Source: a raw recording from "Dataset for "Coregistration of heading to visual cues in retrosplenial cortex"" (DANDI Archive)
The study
The authors use two-photon calcium imaging through a cranial window over posterior dysgranular retrosplenial cortex in awake, head-fixed mice inside a round, air-floated chamber with visual cues on its wall. Heading relative to the wall changes when a motor turns the chamber, the mouse moves it with its paws, or the mouse itself is turned. The collection was made to study how this cortex relates the sense of heading to visual landmarks.

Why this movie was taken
It is one of many recordings, not chosen for what it shows. Female mouse SKKS125 moves the chamber freely with its paws. Excitatory neurons express GCaMP6s (Slc17a7-Cre; brighter when calcium rises with firing). Single fluorescence panel, 1.36 µm per pixel, field about 650 µm wide. 150 frames, 0.4 s apart (0 to 59.6 s), each averaging 4 raw frames, at 10 raw frames/s as in the paper (the file states about 20). Sideways motion was corrected; focus shifts and bleaching were not. Fixed contrast, light smoothing; orientation may be rotated or mirrored. Recorded floor speed is mostly 1 to 10 mm/s until about 21 s, then about 20 to 110 mm/s; heading turns moderately at about 10 to 15 s and changes rapidly from about 24 s. Cue positions are not recorded.

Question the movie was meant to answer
Which cells change in brightness, when, and is there any relation to the mouse's heading or movement?

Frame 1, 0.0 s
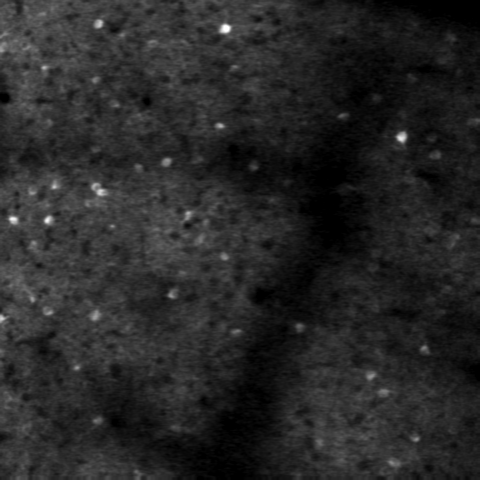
The excitatory neurons of posterior retrosplenial cortex sit where visual input meets head-direction and movement signals. In other work, some of these cells fire at particular headings, and others follow visual landmarks or locomotion. Spikes open voltage-gated calcium channels, and GCaMP6s in the cytoplasm brightens as it binds the entering calcium. Because the sensor decays over roughly a second or more, a brief burst outlasts the spikes, and fast turns will blur together. The mouse is about to go from slow movement to rapid turning, which may change both which cells fire and how strongly.

At the start, with the floor moving slowly, the network looks sparsely active: a few dozen somata stand out from a diffuse neuropil of labelled dendrites and axons. Several, including one of a touching pair, form rings because the sensor is largely kept out of the nucleus. The small dark spots among them are probably resting or unlabelled somata and vessels cut across. The broad dark branching band is probably the shadow of surface vessels, so activity beneath it would be under-reported. One frame cannot separate a firing cell from one with high resting calcium or strong expression; only changes over time can.

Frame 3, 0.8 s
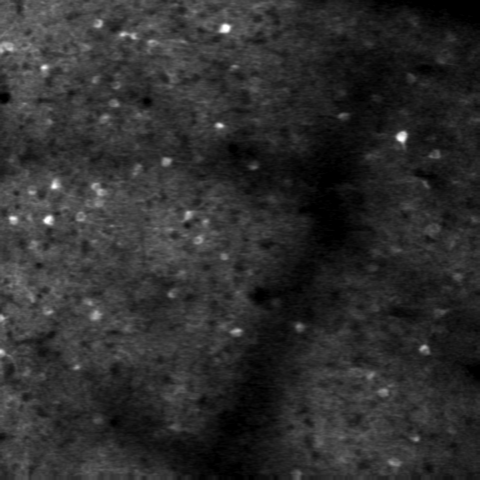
The imaged tissue probably shifted slightly in depth, so most of what looks like new activity here cannot yet be read as firing. By 0.8 s, neurons that were faint or absent show crisp nucleus-excluding rings, one beside the brightest pair of left-hand cells and another in the central cluster, while one of the touching pair and several cells near the lower vessel shadow dim. Over the same 0.8 s, a process comes into view below the brightest soma beside the vessel band, a beaded stretch of neurite lights up near the upper edge, and the dark unlabelled spots change in pattern. Calcium cannot redraw unlabelled structures, so paw movement or posture shifts probably pushed the brain a few micrometres.

Real bursts may be mixed in: the triangular soma near the touching pair was already brighter at 0.4 s, when most of its neighbours looked unchanged, and stayed bright. With the floor slow, nothing here can be linked to heading.

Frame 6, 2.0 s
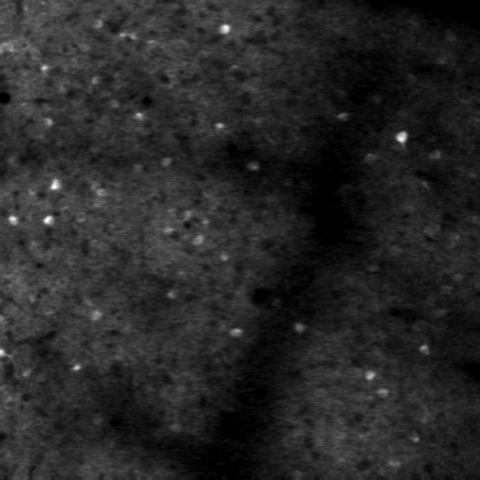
Part of this exchange of visible neurons is probably still focal, but the tissue is now moving less than before, so ordinary sensor decay is also possible. Between 0.8 and 2.0 s the nucleus-excluding ring beside the brightest left-hand cells, the nearby touching somata and a round soma above the central cluster fade step by step, while other somata emerge just as gradually, among them one near the small dark vessel profile in the upper left and one beyond the vessel shadow. A thin neurite running from the triangular soma toward the touching cells appears at 1.2 s and is lost by 2.0 s, as expected if it crosses the plane obliquely. The whole field dims by about 15%, but the pattern of unlabelled dark spots changes only about as much as expected for such a gap.

The touching somata fade over about a second, which GCaMP6s decay after a burst could also produce, so focus and calcium cannot be separated here. The triangular soma and its two bright neighbours below remain bright, so they may be large in depth, strongly expressing or persistently active. No heading or movement response can be assigned yet.

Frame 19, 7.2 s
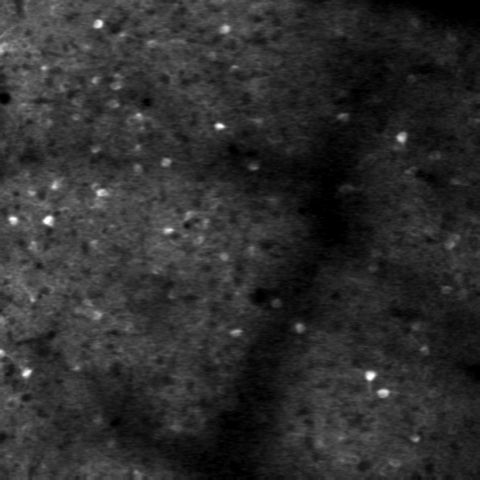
Individual neurons now give good evidence of firing, because several change while their neighbours and the unlabelled dark pattern hold steady. The clearest is the lower soma of the pair beyond the vessel shadow: it is faint through 4.8 s, brightens by 5.2 s, is bright with a sideways process at 5.6 s, and is still raised at 7.2 s. Its partner had already brightened by 2.8 s, so the two were not simply brought into focus together. Calcium held up for this long suggests repeated spiking.

By 4.8 s, a soma near the upper left edge, one at the lower left and one in the central cluster have also brightened. A ring-shaped soma fades and a small bright spot appears nearby, so some small depth change remains. Of the trio judged steadily bright earlier, the triangular soma dims by 7.2 s, while one neighbour sags to half its brightness by 5.6 s and then nearly doubles between 6.4 and 6.8 s, probably a fresh burst. These bright cells are therefore active, not just strongly labelled.

The floor is still slow and heading stays within about 6°, so these changes reflect ongoing activity or a fixed heading, not turning.

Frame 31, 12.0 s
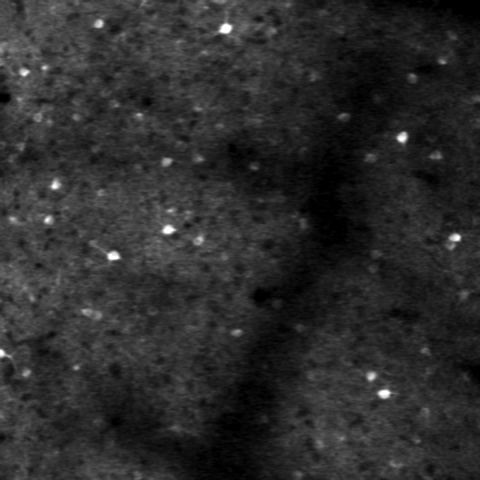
As the mouse begins to move and the chamber starts its moderate turn, neurons brighten together with a change in imaging depth, so most of this new set cannot be called firing. By 9.2 to 9.6 s, when the floor has barely started to move, the neuropil is about an eighth brighter and several somata rise at once, among them the triangular soma and the bright soma beside the vessel band. A shared movement or arousal signal could do this, but so could the first few micrometres of displacement.

From 10.0 s the unlabelled dark pattern starts to change. In the same second a soma below the left-hand group emerges as a ring, fills to become one of the brightest cells by 12.0 s and shows a neurite from 11.2 s. A central-cluster soma and one near the far edge beyond the vessel shadow rise on the same schedule, while the touching somata vanish and several upper-left rings disappear. The dark pattern changes most strongly around these newcomers, so arrival in focus explains them at least as well as spikes summing in GCaMP6s.

Beyond the vessel shadow, the upper soma of the earlier pair dims by 12.0 s while its partner stays bright, which may be independent activity or depth. One turn cannot separate heading tuning from turning, paw effort, arousal or displacement.

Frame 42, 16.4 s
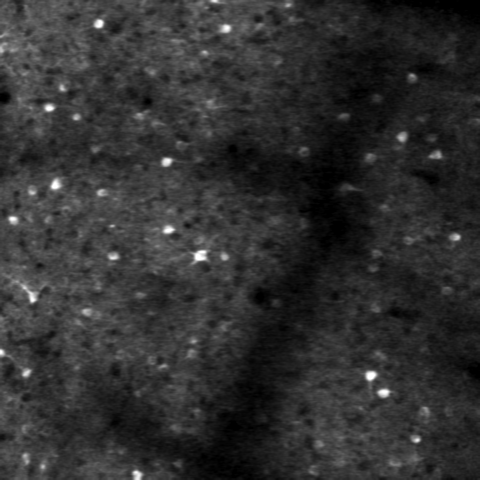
The set of visible neurons changes again as the moderate turn ends near 15 s, largely because the tissue moves back toward its earlier depth. The soma below the left-hand group, which came up with the turn, stays bright through 14.8 s, loses its neurite first and has faded by 16.4 s. One of the touching somata that vanished as the turn began returns between 15.2 and 16.4 s, the same second in which this soma fades. An exchange of that kind points to focus, so the fading is weak evidence that spiking stopped with the turn.

A multipolar neuron in the central cluster is faint at 14.8 s, then bright with radiating dendrites by 16.4 s, having more than doubled in one step at 15.6 s. At the lower left, a neuron's dendrites are already faintly visible from 14.4 s, and its soma and branches brighten sharply only between 16.0 and 16.4 s. Such abrupt rises at places already marked by faint structure favour calcium entry, although the unlabelled dark spots are changing too. Beyond the vessel shadow, the upper soma of the pair recovers.

One turn cannot separate new heading from stopping, arousal or the tissue settling back.

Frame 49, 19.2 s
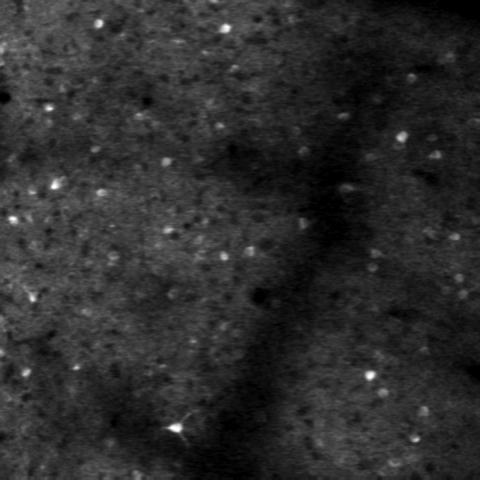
Activity continues to pass between individual neurons after the moderate turn has ended and while the floor is still slow. The clearest newcomer is a multipolar neuron at the edge of the lower vessel shadow. Only a faint soma marks its place at 16.4 s; soma and dendrites brighten at 17.6 s, grow stronger by 18.4 s and stay bright to 19.2 s. That favours calcium entry, probably from a spike burst, although a small depth shift could sharpen the dendrites.

The central multipolar neuron stays bright until about 17.2 s, then fades over roughly 1.5 s, while the soma beside it persists. This fits GCaMP6s decay after spiking stops. Beyond the vessel shadow, the lower soma of the pair dims while its partner stays bright, again showing independent activity. Faint rings still come and go, so focal drift continues.

The newcomer began more than two seconds after the turn, so turning itself is an unlikely trigger; the new heading or ongoing activity remains possible.

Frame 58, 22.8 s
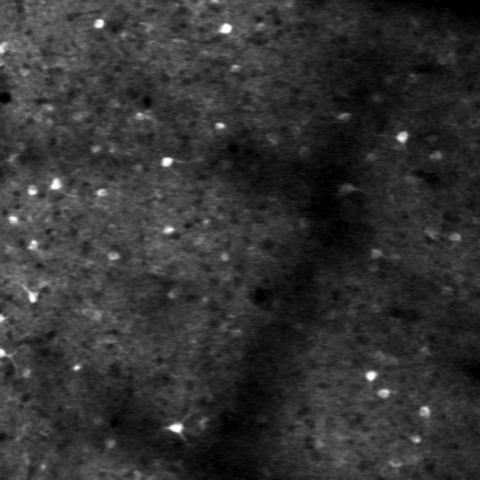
Several neurons brighten around the change from slow to faster floor movement at about 21 s, and the earliest of these rises are probably real firing because the unlabelled dark pattern holds steady until about 22 s. A neuron at the lower left with two diverging dendrites is faint through 20.8 s, then doubles in one step at 21.2 s and stays bright to 22.8 s. The multipolar neuron by the lower vessel shadow had been slowly fading and brightens again by 21.6 s, probably a second burst. A soma near the left end of the upper vessel shadow climbs from 21.6 s to a strong peak with a thin process at 22.8 s, as expected if spikes accumulate.

Two left-hand somata are already brighter at 20.0 s, before the speed-up, and two central-cluster somata fade, so this is not a uniform gain increase. Locomotor effort or arousal could recruit some of these cells.

By 22.8 s the dark pattern begins to change, and the lower soma of the pair beyond the shadow rises only then, so its brightening may be focal. Faster movement probably shifts the tissue. Rapid heading change begins only at about 24 s, so it cannot have caused these rises.

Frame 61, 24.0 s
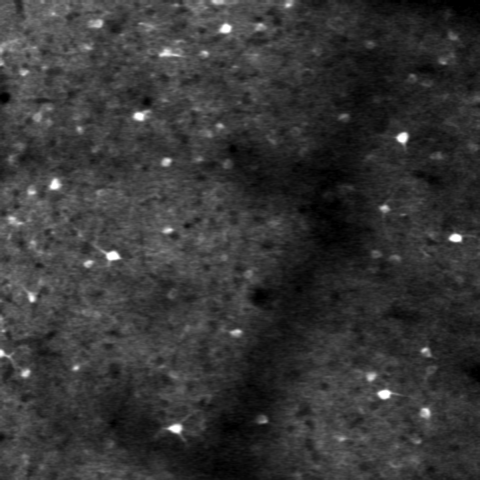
Before the rapid heading change has properly begun, the tissue makes another lasting depth step, so most of the newly bright neurons cannot be read as newly firing. The soma below the left-hand group and one near the far edge beyond the vessel shadow are dim at 22.4 s, partly raised at 22.8 s and bright by 23.2 s. Both also came up together as the moderate turn began, and both dimmed as the tissue settled back afterwards. Now the unlabelled dark pattern changes again, most strongly around the far-edge cell, and again resembles its state during that turn. The same cells reappearing with the same depth is the simplest reading. Movement-related firing during both episodes is the alternative.

Beyond the shadow, the lower soma of the pair brightens by 23.2 s as its partner fades, in the region where the pattern changes most, so this is no longer clean evidence of independence. The soma beside the small dark vessel profile climbs over about 1.2 s, as if spikes were accumulating in GCaMP6s, but it too may be coming into focus. The soma near the upper vessel shadow declines gradually and loses its process.

Floor movement accompanies both depth steps, as axial shifts of several micrometres can occur in awake mice (PMC7318612).

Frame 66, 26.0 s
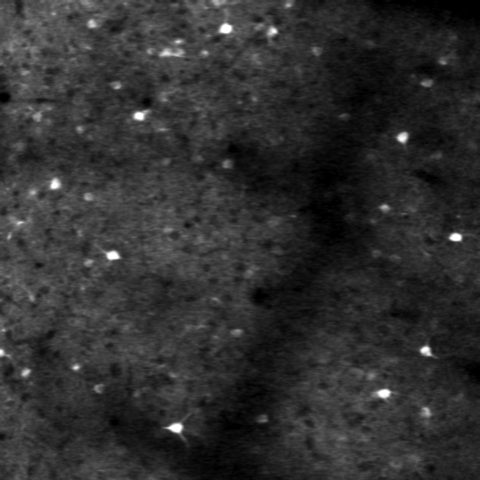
As rapid heading change begins at about 24 s, individual neurons brighten while the brightest population largely holds, so there is no network-wide response to turning. The best candidate for new firing is a soma beyond the lower vessel shadow: partly raised at 24.0 s, brighter by 24.4 to 24.8 s and strongest at 26.0 s with a process showing, as expected from repeated spikes. A soma near the upper edge rises several-fold in one step at 25.6 s and holds, another likely burst. Nearby the first, the upper soma of the earlier pair keeps dimming steadily while its partner stays bright.

A soma near the left end of the upper vessel shadow fades progressively over the two seconds, which would fit GCaMP6s decay, but several other left-hand and central somata fade with it as the depth keeps drifting. The soma below the left-hand group and the multipolar neuron by the lower shadow stay bright. That says little about tuning, because heading moves only about 60° between 24 and 25.5 s and both cells are at the ceiling of the display range.

Faint, ring-like somata emerge by 24.8 to 25.2 s as other cells and dark spots vanish, so some turnover is focal. The first seconds of turning cannot separate heading from effort.

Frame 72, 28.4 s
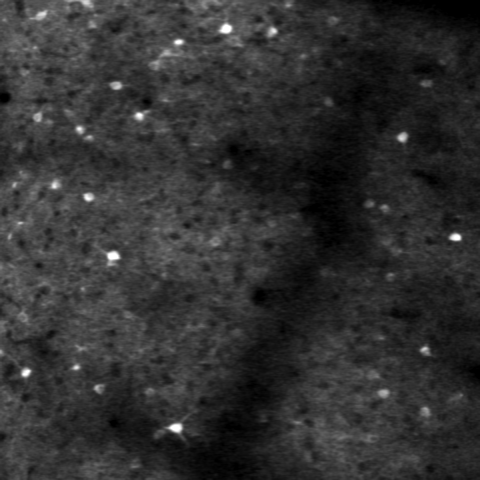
During rapid heading change, some activity is probably handed between neurons, and then the tissue makes its largest depth jump so far. Beyond the lower vessel shadow, two bright somata dim progressively and their processes recede, as expected from GCaMP6s decay after spiking slows, although the plane is drifting. The soma beside the small dark vessel profile and the brighter of the left-hand somata also decline. Meanwhile, a soma just below the latter brightens by 26.4 s and persists, and two adjacent somata in the upper left rise in steps from 27.6 s, suggesting accumulating spikes.

At 28.4 s, however, several ring-like somata and neurites appear together at places that showed no cell in any earlier frame, neuropil brightens by about a tenth, and dark spots rearrange across the field. So the return of the soma above the small vessel profile, which starts here, is weak evidence of firing.

The soma below the left-hand group stays bright throughout while the chamber passes through widely different headings, which argues against sharp tuning, but clipping of its signal could hide modulation. Staggered, opposite changes could reflect passing headings, movement or depth, and the interval is too short to show the same cells returning at the same heading.

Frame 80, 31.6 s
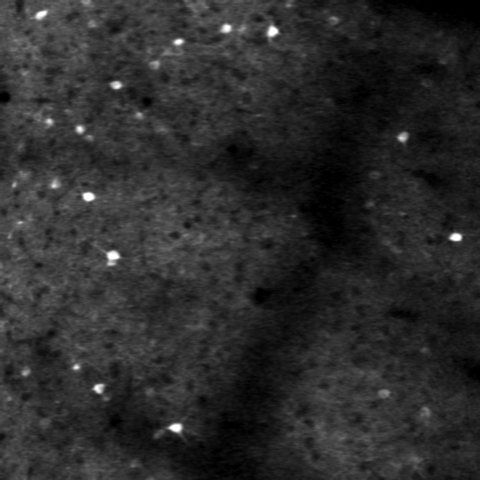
During continuing rapid heading change, some neurons rise and decay on their own schedules in a plane that has shifted and does not go back. The rings and fine dendrites that crowd the central cluster by 28.8 s thin out by 31.2 s as the tissue relaxes part of the way, but the unlabelled pattern stays closer to the new state than to the one before the jump, and a bright upper-left soma that first appeared with it persists. The soma above the small vessel profile peaks at 28.8 s and sags with this relaxation, so its outlasting the rings is not good evidence of firing.

Better candidates rise after the jump. One of the left-hand somata climbs from 28.8 to 29.6 s and holds. A soma near the upper edge and a lower-left soma each jump in the same frame at 30.0 s and stay bright, as expected from repeated spiking, with little change in the dark pattern. Their shared step may be common input or chance. The soma beside the small vessel profile fades steadily over three seconds, fitting slowed firing and sensor decay.

The soma below the left-hand group sags to about two thirds by 30.4 s, then recovers with its neurite, which weakens the case against sharp tuning, although a focal dip could explain it. Whether heading, effort or depth sets these times cannot be told from single occurrences.

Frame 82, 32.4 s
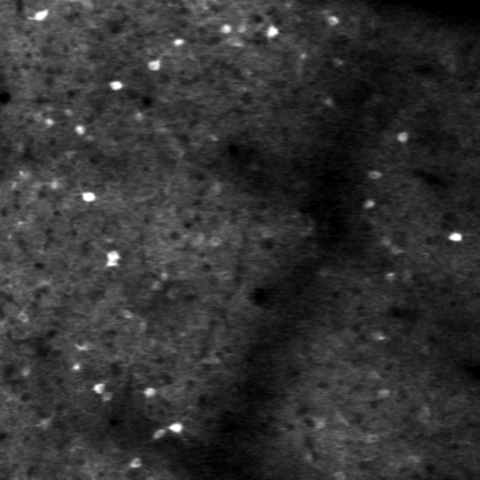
The tissue moves forward in depth again, back to where the 28.4 s jump had taken it, so the sudden gain in visible neurons is better read as resampling than as a network burst. The population is nearly unchanged from 31.6 to 32.0 s. Then, by 32.4 s, faint nucleus-excluding rings and short neurites appear together in the central cluster, at the lower left and beyond the vessel shadow, while unlabelled dark spots rearrange. The multipolar neuron by the lower shadow keeps its bright soma but largely loses its dendrites as its neighbour sharpens. Calcium decay would rarely erase dendrites that fast.

A soma near the multipolar neuron and another in the upper left brighten about threefold in this one step. Both had appeared at 28.8 s, faded as the tissue relaxed, and now return together with the rings, so focus explains them without a burst. The soma above the small vessel profile and the second soma touching the one below the left-hand group rebound in the same step. If vigorous paw movement drives these jumps, they could mimic movement or heading responses.

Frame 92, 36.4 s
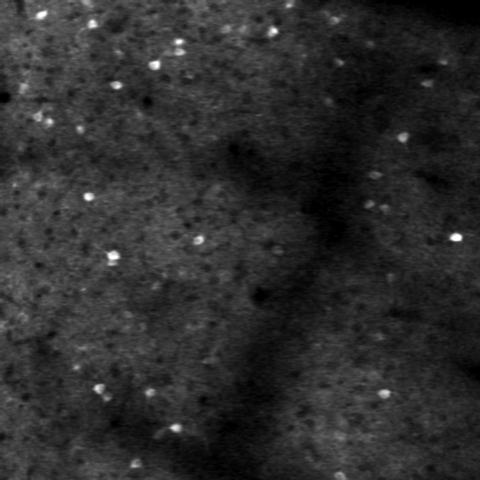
Two neurons give good evidence of firing as the rapid turning continues, again without recruiting the whole population. In the central cluster, one of two adjacent nucleus-excluding somata stays faint through 34.4 s, nearly triples by 34.8 s, peaks at 35.2 s and fades by a third by 36.4 s, while its neighbour rises only as much as the other faint rings do at that moment. A spike burst followed by GCaMP6s decay fits best. Beyond the lower vessel shadow, a faint soma nearly triples in a single step at 35.2 s and shows a process by 35.6 s. The unlabelled pattern around it is unchanged across that step, so this is one of the cleanest onsets so far.

The soma above the small vessel profile dips at 34.4 s and rebounds at 34.8 s. Several other cells share that dip, so it is partly focal. The far-edge soma beyond the shadow dips just as the rings come forward at 34.8 to 35.2 s, as a cell on the other side of the plane would. By 36.4 s, the multipolar neuron and several left-hand somata dim, while ring-like somata appear in the upper left; this mixes possible decay with renewed drift. The onsets could reflect passing headings, but one event per cell cannot show tuning.

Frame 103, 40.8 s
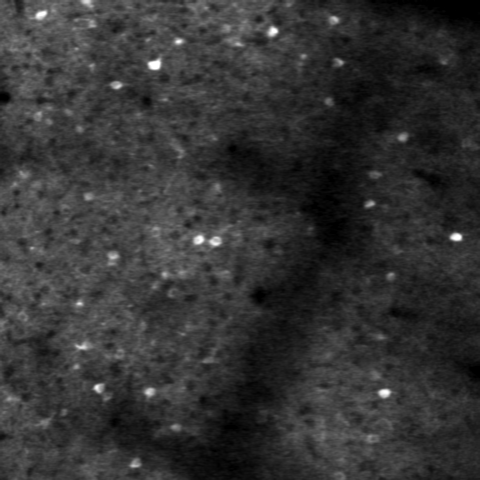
The tissue recedes in depth between about 36 and 40 s and then steps forward again, so most of the fading here is shared and only a few changes stand out as firing. Two bright somata below the left-hand group fade over about three seconds and stay dim at 40.8 s, but the faint rings, the upper-left somata that arrived with the 28.4 s jump and the soma above the small vessel profile fade over the same seconds. GCaMP6s decay and defocus are therefore mixed, and this decline says little about the tuning of the soma below the left-hand group. The far-edge soma beyond the vessel shadow stays bright throughout, so there is no general silencing.

Before the plane returns, a triangular lower-left soma climbs from 38.4 to 40.0 s, and a soma beyond the lower shadow, which had been fading, nearly doubles in one step at 40.0 s. Both precede the forward step, as renewed spiking would.

By 40.8 s, rings, short neurites and bright neuropil appear together, so much of this gain is focal. The two adjacent central somata brighten strongly at once, the right one from nothing as it has with each previous forward step, the left one doubling. A shared burst is possible, but persistence must decide. One pass cannot establish tuning.

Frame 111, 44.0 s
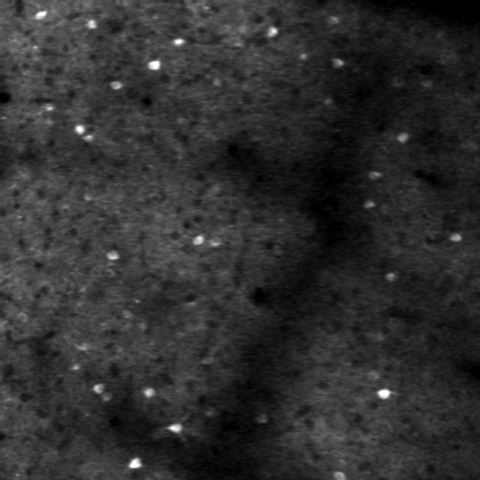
The multipolar neuron by the lower vessel shadow probably fires a fresh burst during the rapid turning, giving the clearest reactivation so far. Its soma is faint through 41.2 s and slightly raised at 41.6 s, then more than doubles by 42.0 s with radiating dendrites. The dendrites recede by 44.0 s while the soma stays bright, as expected if calcium clears faster from thin processes, although drift may help. Because this neuron was also active before the fast floor movement, fast turning alone cannot explain its firing. The recorded heading is about 175° at this burst and was about 200 to 210° at its two earlier onsets near 17.6 and 21.6 s, so a loosely preferred heading is possible, but the mouse has also passed these headings without a visible new burst.

A soma below it brightens by 42.0 s and holds. In the upper left, the lower of two adjacent somata rises first, and the upper nearly triples in one step at 43.6 s.

The two central somata outlast many nearby rings, then dim unevenly, the right one more. That would fit a burst near 40.8 s followed by sensor decay, but the right one also dips and rebounds with the surrounding rings, so depth contributes. A soma near the far edge beyond the shadow also fades, so recruitment remains selective.

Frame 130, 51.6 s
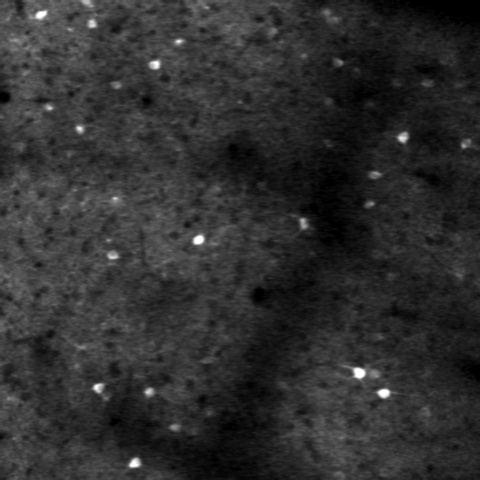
During the continuing rapid turning, a neuron beyond the lower vessel shadow probably fires strongly, giving one of the clearest onsets so far. Its soma is barely visible through 46.8 s, rises fourfold by 47.2 s, is bright with a process by 48.0 s, weaker at 49.2 s, then steps up again at 49.6 s. Its faint neighbour and the bright soma below change little, and the unlabelled pattern around it holds, so renewed spiking fits better than refocusing. The left central soma rises in the same frame, 47.2 s, and holds, so the two may share input or coincide by chance.

The multipolar neuron dims from about 46 s and loses its dendrites, as GCaMP6s would decay after its burst. The bright soma beside the vessel band climbs more than threefold between 47.2 and 49.6 s, and one against that band emerges with a process by 50.4 s, though drift could contribute there.

Neuropil, faint rings and the right central soma swell and shrink together about every two seconds, probably a small depth rocking driven by paw strokes. Those shared swings are not firing.

Heading now sweeps at roughly 70° per second, a full turn about every five seconds. The soma below the multipolar neuron stays bright for more than a turn, which argues against sharp tuning, though its signal is partly clipped.

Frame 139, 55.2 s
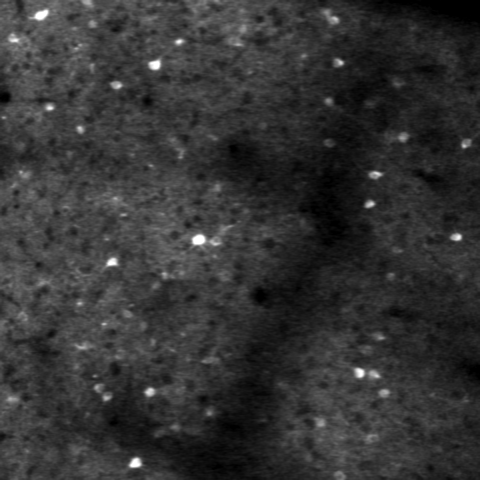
Firing probably passes between individual neurons again as rapid turning continues, before another depth swing. The strong neuron beyond the lower vessel shadow loses its process by 52.8 s and its soma is dimmer by 55.2 s, while the soma below fades earlier, from 52.8 s, so these close neighbours share no single drive. The dimming fits GCaMP6s decay, helped perhaps by drift. Their formerly faint neighbour brightens only slightly from 52.8 s, along with other faint rings, so that change may be focal. Toward the far edge, a soma absent at 52.8 s rises about fivefold in one step at 53.6 s and holds, a good candidate for a sustained burst because the rest of the field hardly changes at that step.

The triangular lower-left soma fades as its touching partner becomes clearer. The left central soma stays bright and shows short dendrites from 53.6 s, consistent with continued spiking. It has now been bright through more than one full turn of the chamber, so it is probably not sharply heading-tuned, although clipping could hide modulation.

By 55.2 s, rings, neurites and dark spots change together. The bright soma now just below the faded left-hand one is a different cell, about 10 µm away, and the right central soma's return is probably focal.

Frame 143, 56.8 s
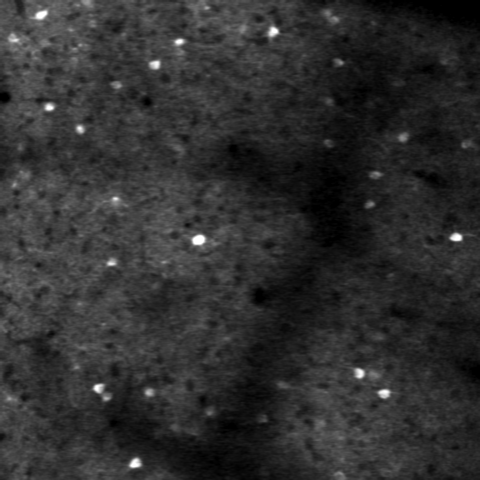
Several neurons begin firing on separate schedules while the tissue swings back in depth during the continuing fast turning. The clearest newcomer lies near the upper edge: its soma is barely detectable at 55.6 s, partly risen at 56.0 s, bright at 56.4 s and still climbing at 56.8 s, against the general loss of faint structure, so a spike burst is likely. At the lower left, one of two touching somata brightens by 56.0 s while its partner does not. Beyond the lower vessel shadow, the soma below the former strong pair rises sharply at 56.4 s while the left-hand member of that pair changes little, again showing no shared local drive. The right-hand member fades, but so do the other faint rings. A small soma in the left-hand area climbs with fine processes, though refocusing could contribute there.

Rings, neurites and the right central soma fade together, supporting the focal reading of its return. The left central soma stays bright but loses its dendrites, probably through the same swing. Several somata beyond the upper shadow dim together on the two-second depth rocking, so their decline is mostly focal. These new onsets are single events and cannot be tied to a heading.

